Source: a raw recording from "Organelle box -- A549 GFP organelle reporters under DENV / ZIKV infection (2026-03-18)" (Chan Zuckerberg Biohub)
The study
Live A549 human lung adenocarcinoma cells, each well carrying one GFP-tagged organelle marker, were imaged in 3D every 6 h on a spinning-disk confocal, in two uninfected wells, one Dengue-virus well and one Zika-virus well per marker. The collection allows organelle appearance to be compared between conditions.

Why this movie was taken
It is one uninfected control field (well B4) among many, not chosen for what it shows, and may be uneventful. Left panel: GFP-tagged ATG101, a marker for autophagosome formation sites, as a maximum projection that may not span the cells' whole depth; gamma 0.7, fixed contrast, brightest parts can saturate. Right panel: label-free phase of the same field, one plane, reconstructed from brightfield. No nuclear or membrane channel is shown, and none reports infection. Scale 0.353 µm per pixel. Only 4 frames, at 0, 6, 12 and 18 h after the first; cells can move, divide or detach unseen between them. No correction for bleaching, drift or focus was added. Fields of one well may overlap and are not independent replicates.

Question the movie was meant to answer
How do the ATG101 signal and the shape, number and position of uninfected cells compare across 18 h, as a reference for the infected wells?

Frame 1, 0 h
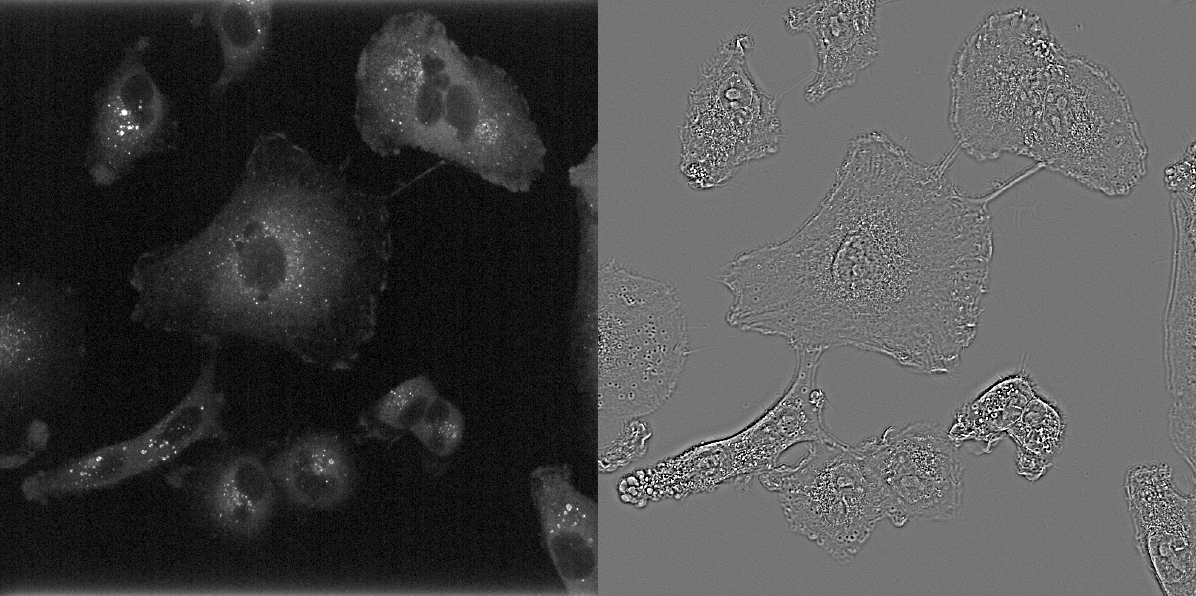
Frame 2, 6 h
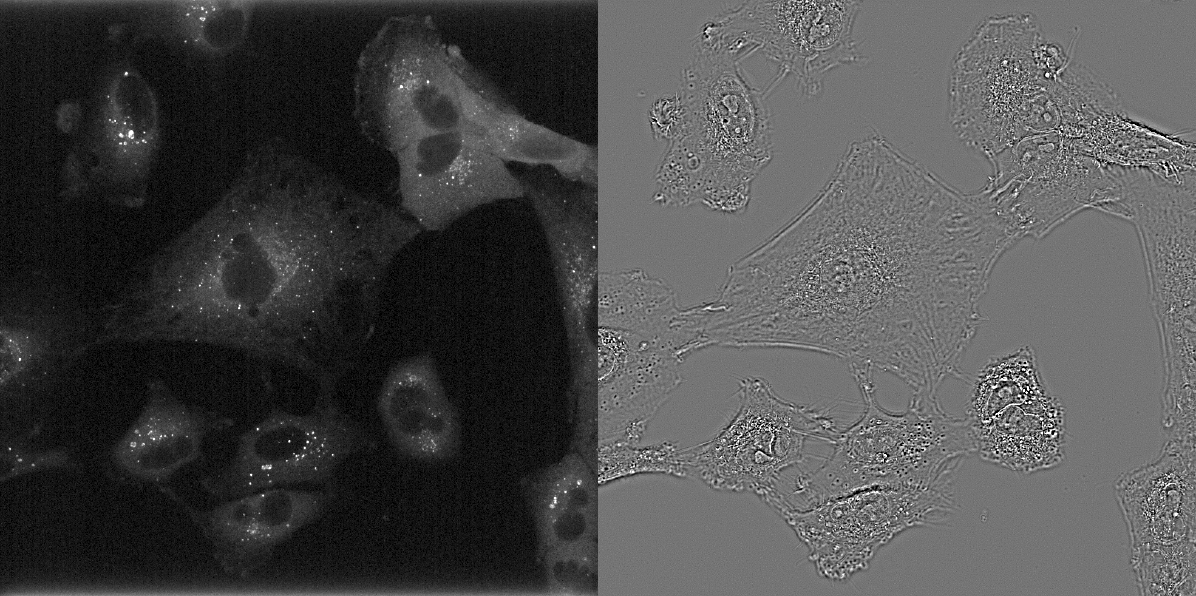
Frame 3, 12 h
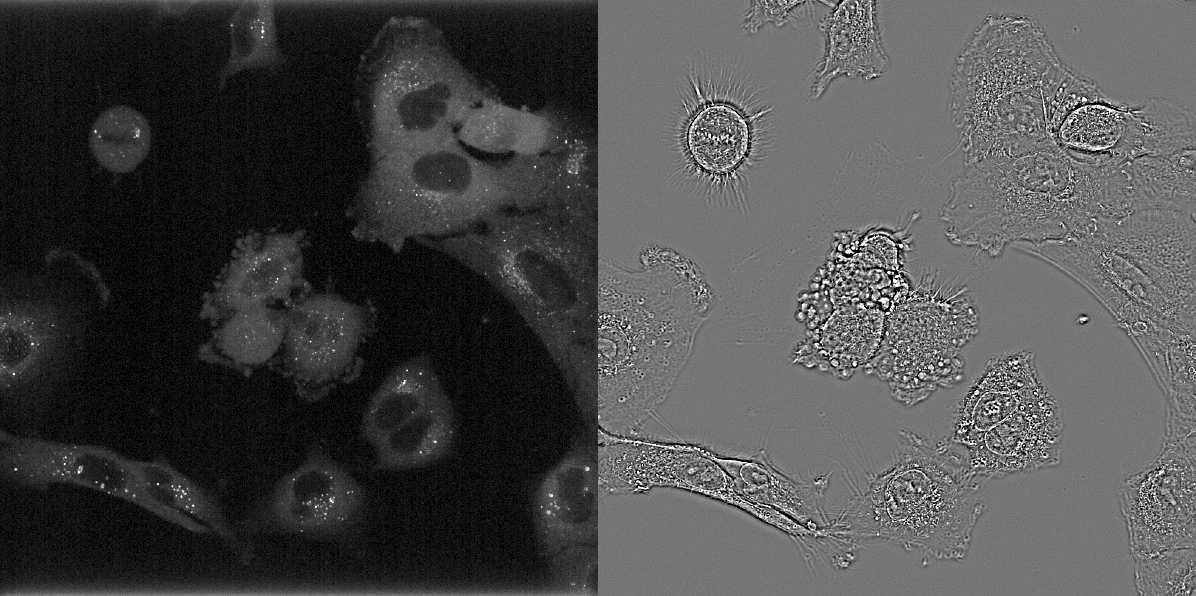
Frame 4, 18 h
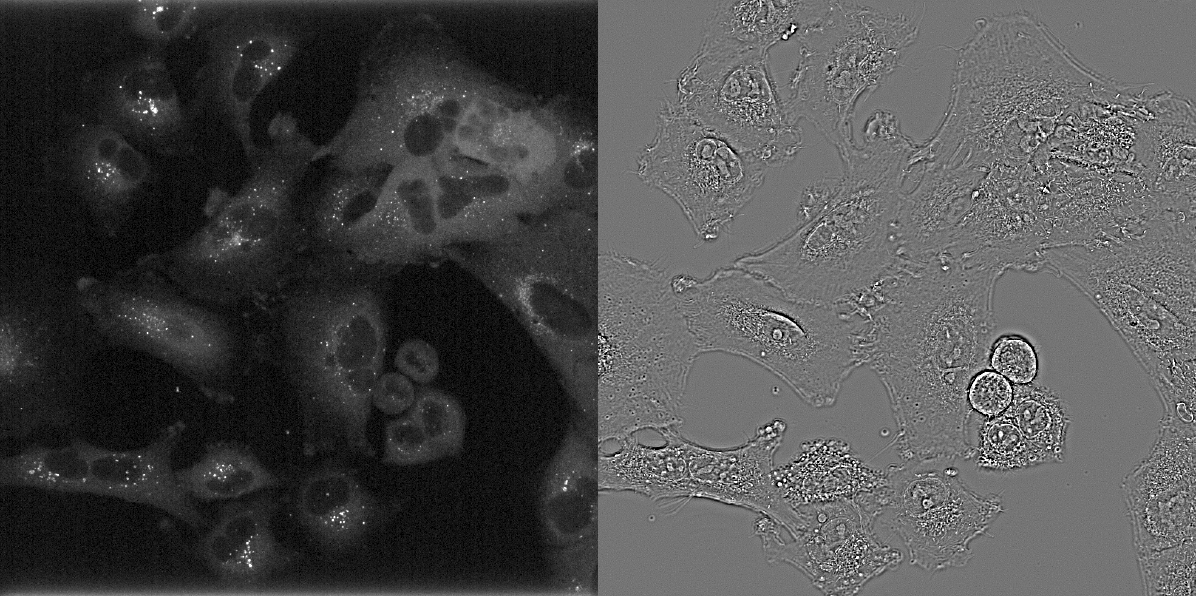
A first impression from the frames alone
The giant central cell is replaced by at least three blebbing bodies and then at least four broad cells, a possible multipolar division. Seen: one very broad cell with a large nuclear shadow at 6 h, at least three touching blebbing bodies in its place at 12 h, and at least four spread, nucleated, dim cells around the site at 18 h. Established: polyploid cancer cells with extra centrosomes can divide three or four ways, and blebbing is common in late mitosis and early respreading. Inference: a tripolar or tetrapolar division in which most or all products survive long enough to spread. Respreading argues against apoptosis. A four-way split with one hidden body would fit the count, but one lower cell is unaccounted for and immigrants are possible.

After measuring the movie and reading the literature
Giant uninfected cell may have divided three ways
In an untreated lung cancer culture, one very large cell was replaced within six hours by a cluster of probably three touching, blebbing bodies and six hours later by spread cells, which fits a single division into three or possibly four, although the division itself fell between pictures.

Tests that would prove the claim could not be run: there is no DNA, spindle or membrane channel, no z-stack, and six hours pass between frames. The claim is therefore an inference from one event.

Seen: at 0 and 6 h the centre is filled by one very broad cell, footprint about 4,870 µm2, with a large nuclear shadow and small satellites. Its nucleus (241 µm2) exceeds the six other nuclei measured at 6 h (71-164), but some large nuclei elsewhere in the field at 12-18 h reach 215-242. At 12 h a blebbing cluster of 2,171 µm2 lies inside that footprint. By eye it has three touching bodies, with nucleus-like shadows in two. At 18 h three broad cells meet there at a debris-marked hub, and a fourth dim cell abuts them under a bright neighbour.

An added body count is mixed: two bodies at three thresholds, three at two, never four. Two doublet controls give two at most usable thresholds and a metaphase cell gives one at four of five, while a third doublet largely failed. It rejects a single body, only weakly supports three, and does not support four. Thin lines over the vacated area suggest rounding in place, but two areas near other cells are comparable or stronger.

I think a division at least three ways is about 70% likely. The main rival is a two-way division joined by a neighbour: one lower cell is not clearly found at 12 h, and puncta brightness separates only one of three lower cells from the bodies. Blebbing alone is not diagnostic; single blebbing cells occur in other wells. Apoptosis is unlikely because spread cells occupy the site afterwards. The four-way version rests on a dim cell whose GFP (88) matches the three (90-91) and not the bright neighbour (151), and on an ambiguous phase dome.

Projection could merge or hide bodies and nuclei, and so alter the count and conceal a nucleus in the lower-left body. It could not create the replacement of one broad cell by the cluster, which phase also shows. Drift, duplication and saturation do not explain it.

It is not repeated in 0 of 5 other movies, weak evidence at this spacing. There is no source paper. Spontaneous multipolar mitosis with surviving progeny is established in untreated MCF10A, and multipolar divisions were followed in lung lines including A549 under CDK2 inhibition with vehicle controls. What remains is one likely example in untreated A549: ordinary in kind, and a caution that control wells contain giant cells that divide abnormally. Cause, ploidy and later fate are untested.

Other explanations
1. Two-way division plus one neighbour that moved in, about 22%. For: one lower cell unaccounted for; upper body has the clearest nuclear shadow; machine count of 2 at lower thresholds. Against: the best-marked lower cell has brighter puncta (median 204) than any body (51-67), but the other two lower cells (113, 76) are close to that range and puncta may change in mitosis; the immigrant would have to round and bleb in step. A cell hidden in the lower-left strip or cropped at the bottom could explain the shortfall.
2. Mother left or died and unrelated cells gathered, about 5%. Against: no departed giant or corpse seen; lines suggest retraction in place.
3. Apoptosis, about 3%. Against: spread nucleated cells on the site at 18 h and only small hub debris.
4. The fourth 18 h cell is a neighbour's daughter or immigrant (concerns three versus four), about 60%. For: it adjoins a crowded, dividing group; no fourth body in any machine count. Against: its dim GFP matches the three and not the bright neighbour.

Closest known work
Nearest: PMC13325660 (passages opened). Spontaneous multipolar, mainly tripolar, mitosis at about 1-2% in untreated MCF10A; 99.4% of tripolar progeny survive more than 24 h or to next mitosis. Same: untreated, live, surviving progeny. Differs: breast line, DNA dye, many events. Left as new: only one likely example in untreated A549, which is not a new kind of event.
PMC12128980 (passages opened): time-lapse of multipolar divisions and progeny fates in lung lines including A549, CDK2 inhibition against vehicle; mainly apoptosis under drug. Supplemental A549 figure not seen.
PMC6721694 (passages opened): polyploid MGC-803 and MCF-7 dividing several ways with and without heat; cites binuclear HeLa giving three or four daughters.
PMC2289843 (passages opened): tripolar and tetrapolar mitoses in tumour lines and HEK293 by time-lapse and FISH; a tetrapolar metaphase can end in three daughters.
PMC3071733 (passages opened): lung HK2 cells, asbestos-induced multipolar division; all observed control divisions bipolar.
PMC3208627, PMC11287020, PMC11199982: openings only.

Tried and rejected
Nuclear thresholding leaked; ellipse-bounded thresholds worked better but failed on several 18 h nuclei (47 µm2 for a plainly larger one), so a DNA-conservation test from daughter nuclei was abandoned. Phase registration failed (shifts of hundreds of pixels). Summed GFP was not used, since a maximum projection does not conserve signal. Summed daughter area (about 4,960 against 4,870 µm2) is dropped as evidence: outlines are rough and spread area need not be conserved. Puncta brightness is a weak lineage marker. Body counting is threshold-dependent. Line statistics depend on nearness to other cells.

